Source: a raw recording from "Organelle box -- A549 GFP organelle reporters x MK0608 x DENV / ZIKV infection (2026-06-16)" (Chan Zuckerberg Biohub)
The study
Live A549 human lung adenocarcinoma cells carry one GFP organelle marker and one mCherry virus reporter. Wells combine no infection, dengue or Zika virus with MK-0608, an inhibitor of viral genome replication, or its solvent DMSO. Fields were imaged in 3D every 6 h on a spinning-disk confocal.

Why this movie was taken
It is one of 9 fields of the uninfected, DMSO-treated control in this marker's set, for comparison with the drug and Zika wells; it was not chosen for what it shows. Top left: GFP-G3BP1, a stress granule marker. Top right: label-free phase, one plane. Bottom left: mCherry pAL17, a Zika translocation sensor; from general knowledge, such sensors are anchored in the endoplasmic reticulum and enter the nucleus once cut by the viral protease. Bottom right: merge, GFP green, mCherry magenta. There are 4 frames, at 0, 6, 12 and 18 h after the first; 0.353 µm per pixel. GFP is a maximum projection that may not span the cells' depth. Gamma is 0.7, contrast is fixed and bright parts can saturate. Bleaching, drift and focus are uncorrected. Cells can move, divide or detach unseen between frames; fields of one well may overlap.

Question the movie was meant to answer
Without virus or drug, how are G3BP1 and the sensor distributed in the cells, and does either, or the cell layer, change over 18 h?

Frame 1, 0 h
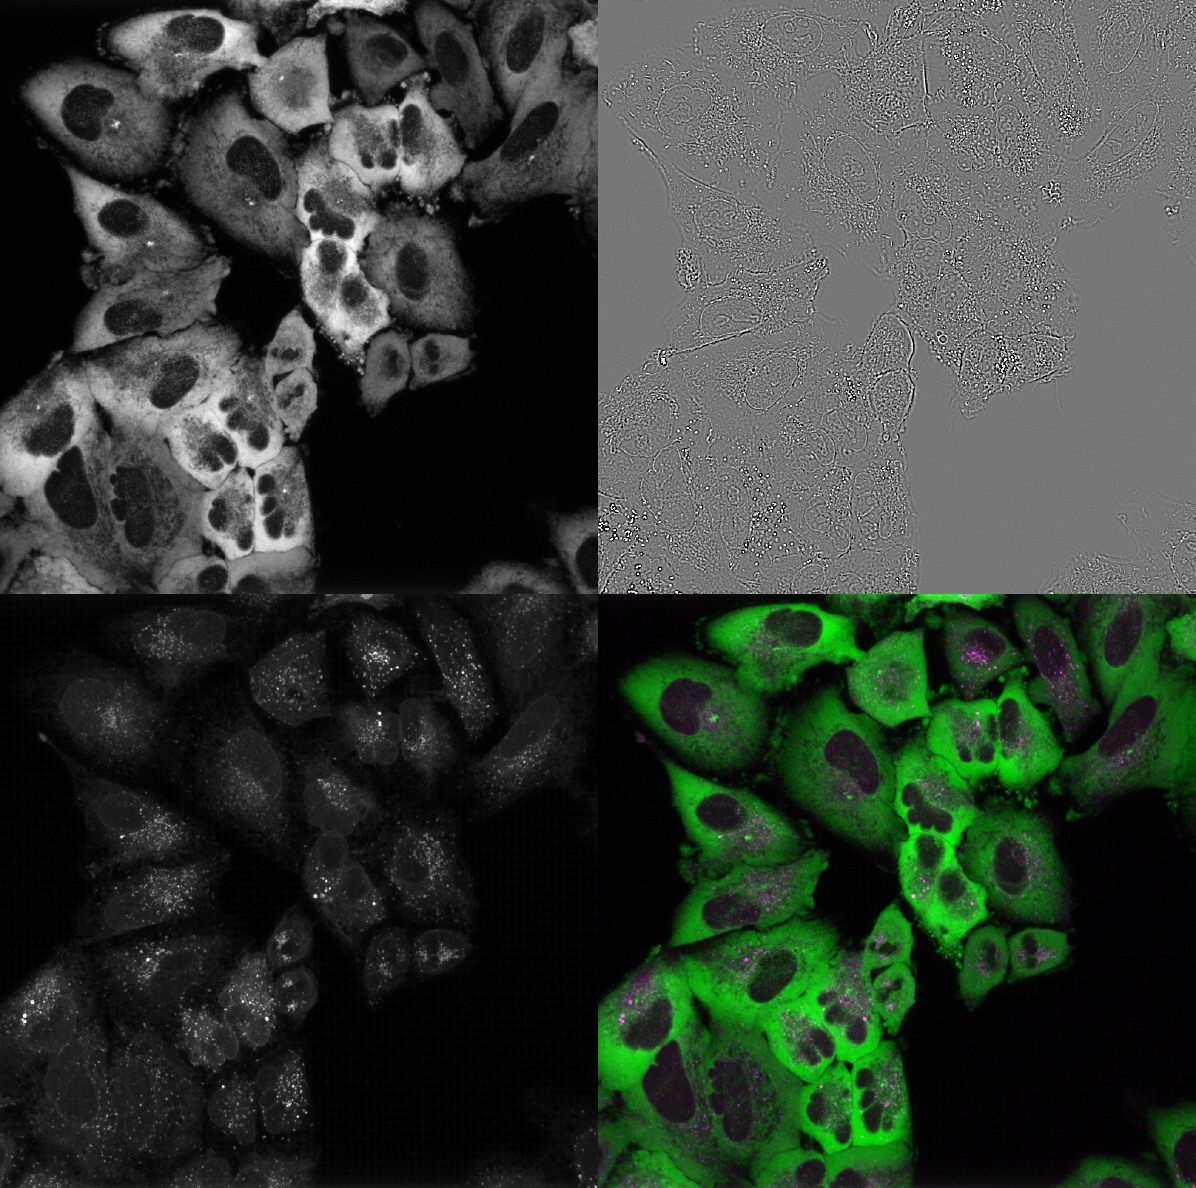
These A549 lung carcinoma cells form an incomplete epithelial sheet beside a large cell-free area. G3BP1 is an RNA-binding protein that normally stays dispersed in the cytosol. In other work, stress that stalls translation releases mRNA from ribosomes, and G3BP1 condenses with it into stress granules. The sensor is expected to sit on the endoplasmic reticulum until Zika protease cuts it. With neither virus nor drug, this field shows how much both reporters vary on their own.

At this first time point the cells look largely unstressed. G3BP1 fills the cytoplasm smoothly and is mostly excluded from nuclei. Roughly a third of the cells hold one or a few bright foci near the nucleus, which could be small granules or local aggregates of the tagged protein. G3BP1 brightness differs between cells, probably through expression level and cell thickness, since the compact cells are among the brightest. Some of these bright cells also carry small G3BP1-filled surface blebs.

The sensor gives a faint haze with nuclear outlines, plus many perinuclear puncta, possibly sensor in lysosomes or autofluorescence. Nuclei show only weak signal, the baseline against which cleavage would be judged.

Several compact cells have lobed or multiple nuclei, suggesting earlier faulty divisions. Two pairs of small cells bordering the gap may be recent daughters, though no division has been seen.

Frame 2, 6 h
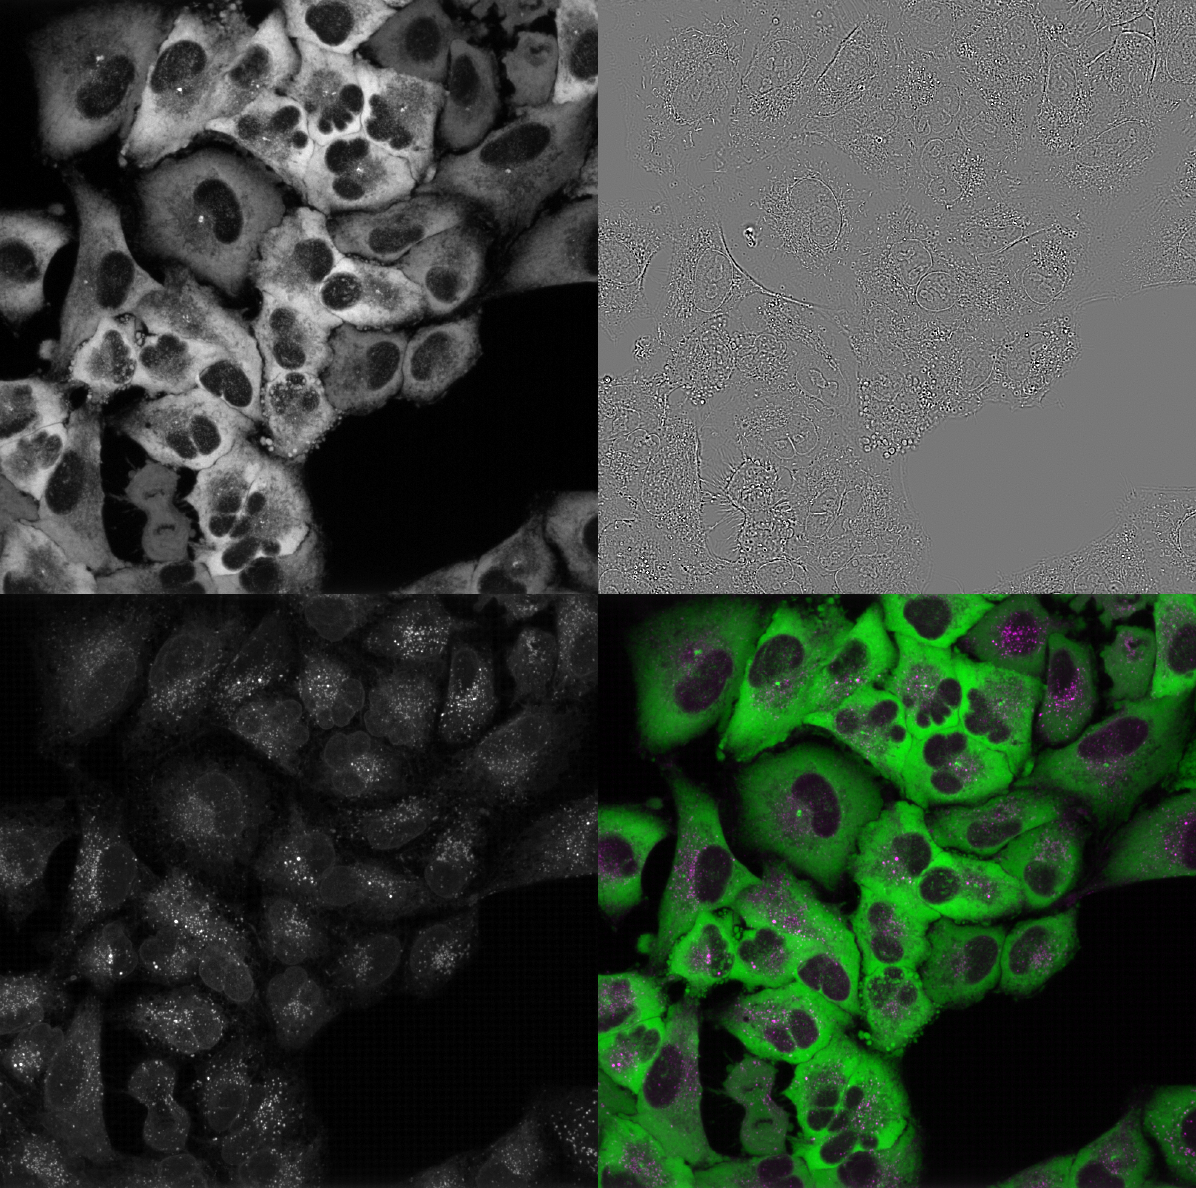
Over these 6 h the cells keep proliferating and rearranging without any sign of a general stress response. In a small opening inside the sheet, one cell is caught at the end of mitosis: its two halves are joined by a narrow waist, and retraction fibres in phase still tether it to the substrate. G3BP1 spreads evenly through both halves except for a thin dark bar in each. The bars lie about 13 µm apart and are probably the two separated sets of condensed chromosomes. There is no wider nuclear shadow yet, so the nuclei probably have not re-formed. A small dim cell in the upper sheet has an irregular G3BP1-poor core and may also be in or just out of mitosis. At the gap edge, a small pair from 0 h seems to persist as larger, flatter cells with fuller oval nuclei, supporting the idea of recent daughters entering interphase.

Cells enter the gap from opposite sides, so migration and spreading contribute beyond drift. G3BP1 otherwise stays diffuse, even in a blebbing cell at the gap edge: its dark compartments are lobes of its nucleus, which the sensor outlines, and the bright dots around them look like G3BP1-filled surface blebs rather than stress granules. Where foci occur, they are often one or two beside the nucleus, many of them near sensor puncta. This favours a centrosome-associated structure or aggregate over scattered stress granules, though neither is proven. The sensor shows no clear nuclear gain, as expected without viral protease.

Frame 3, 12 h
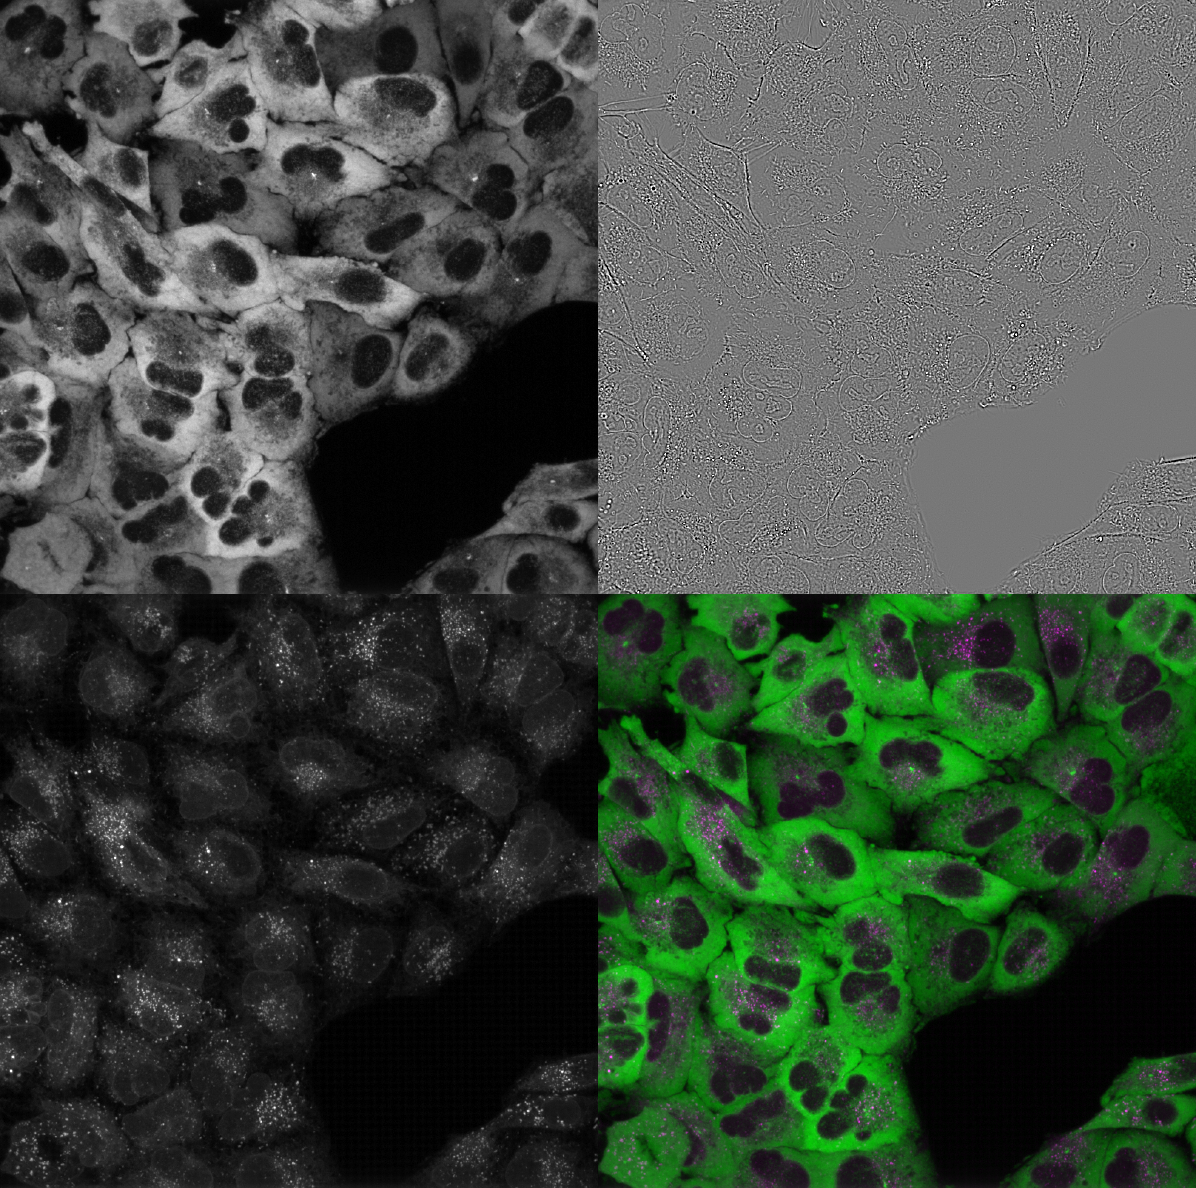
The epithelial sheet becomes more continuous as cells spread and migrate, still without a general stress response. Spaces between cells on the sheet's interior side fill in, and cells on the far side advance into the gap, while the small pair at its edge holds nearly the same place. Division seems to contribute: where one cell was finishing mitosis, two neighbours now have lobed nuclei that exclude G3BP1. They are probably its daughters, back in interphase with restored nuclear envelopes. Further into the sheet's lower corner, a rounded cell is probably in metaphase. G3BP1 fills it except for a central bar about 16 µm long, as expected of a chromosome plate seen edge-on, and the sensor puncta are cleared from a zone around the bar, where the spindle would lie.

The blebbing cell beside the edge pair probably survived: a smooth-edged cell with a similarly lobed nucleus occupies its position, suggesting reversible membrane activity rather than death.

G3BP1 stays largely diffuse, again with one or two juxtanuclear foci in some cells, fitting a local structure or aggregate better than spreading stress granules. The sensor keeps its perinuclear puncta and weak nuclear signal, with no sign of cleavage.

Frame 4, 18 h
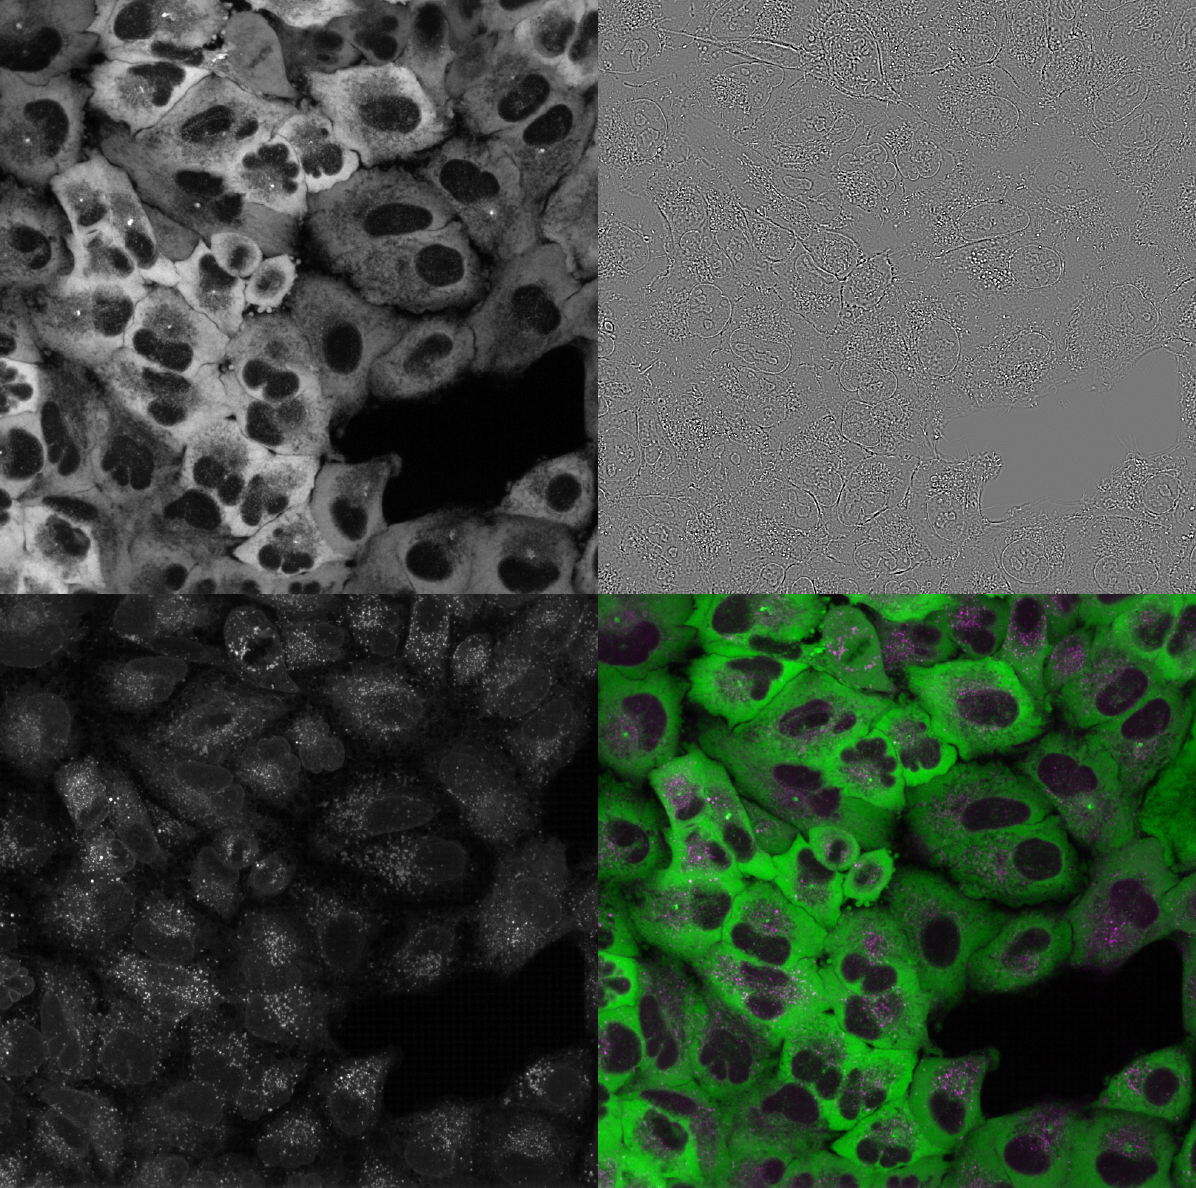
The sheet keeps closing its gap by migration and spreading, and cell-free ground is now only about 5-7% of the field. At the lower end its cells now meet those of the far side, and one extends a ruffled corner into the remaining space. The outer cell of the edge pair has barely shifted, so drift alone cannot explain this, while its partner has moved about 10 µm away from it into the sheet. The openings in the opposite corner have also filled.

Proliferation continues too. Two small, compact neighbours inside the sheet, one blebbing, have small nuclei that already exclude some G3BP1, fitting daughters just out of mitosis. The bright spindle-shaped cell previously nearby is a plausible parent. A rounded cell in the upper sheet has smooth G3BP1, a faint central bar and a sensor-poor zone around it, probably metaphase. Interphase cells replace the earlier rounded one, but its daughters cannot be identified.

G3BP1 remains diffuse, with one or a few juxtanuclear foci in some cells, and the sensor keeps its perinuclear puncta and weak nuclear signal. Over 18 h, then, this control layer moves and divides with no clear stress-granule response or sensor translocation; scattered foci are its background.

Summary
These A549 cells behave as a growing epithelial sheet: cells spread and migrate into free space while division adds new ones. G3BP1 stays mostly soluble in the cytosol and largely outside interphase nuclei, ready to condense with mRNA if translation stalls. The sensor is expected to stay on the endoplasmic reticulum without Zika protease, as a similar Zika reporter does (PMC5850402).

At 0 h the sheet borders a wide gap. At 6 h one cell is finishing mitosis, with G3BP1 in both halves except for a dark bar in each, probably the separated chromosomes. By 12 h two neighbours with lobed nuclei, probably its daughters, exclude G3BP1 again, while a rounded cell elsewhere is probably in metaphase. By 18 h cells from both sides meet at the gap's lower end, another rounded cell is probably in metaphase, and two small neighbours look newly divided. The outer cell of the small pair at the gap edge barely shifts from 6 h onward, so drift alone cannot explain the closure; its partner moves about 14 µm into the sheet. A blebbing cell with a lobed nucleus at 6 h has smooth margins by 12 h.

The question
The movie answers this clearly for overall distribution and partly for brief or rare changes. In all four frames, G3BP1 is diffuse in the cytoplasm and largely excluded from interphase nuclei, with one or a few foci beside the nucleus in some cells; these do not become more numerous. The sensor keeps a faint haze, nuclear outlines and perinuclear puncta, with no clear nuclear gain: its nucleus-to-cytoplasm ratio stays about 0.7-0.9. The layer does change: cell-free ground falls from roughly 26-32% of the field to 5-7%. Short-lived stress granules could form and dissolve between 6 h frames, or lie outside the GFP projection. Both reporters can respond: in two Zika fields of the same dataset, G3BP1 foci rise several-fold, scattered through many cells, and the sensor brightens in many nuclei by 12 h. Neither happens here or in two further fields of this well.

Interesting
1. Many compact, G3BP1-bright cells have lobed or multiple nuclei at every time, but so do some dimmer cells, including the probable 6 h daughters. Faulty chromosome segregation or failed cytokinesis could explain them. The shapes are clear; the cause and any link to G3BP1 level are uncertain. Imaging labelled histone every few minutes in high and low expressers and parental cells would test both.

2. G3BP1 foci are often single or paired beside the nucleus, suggesting a centrosome-associated structure or aggregate, and differ from the many scattered granules of the Zika fields. I am moderately sure of the position, unsure of the identity. Staining for pericentrin, endogenous G3BP1 and poly(A) RNA, plus cycloheximide, which dissolves classical stress granules, would distinguish these.

3. Mitosis does not seem to dim G3BP1 consistently. The 6 h dividing cell is dimmer than about three quarters of measured cells, but the rounded 12 h and 18 h cells lie slightly above the median. Differences in expression are the simplest explanation; with three cells, confidence is low. Integrating full-depth GFP through mitosis in tracked cells would test it.

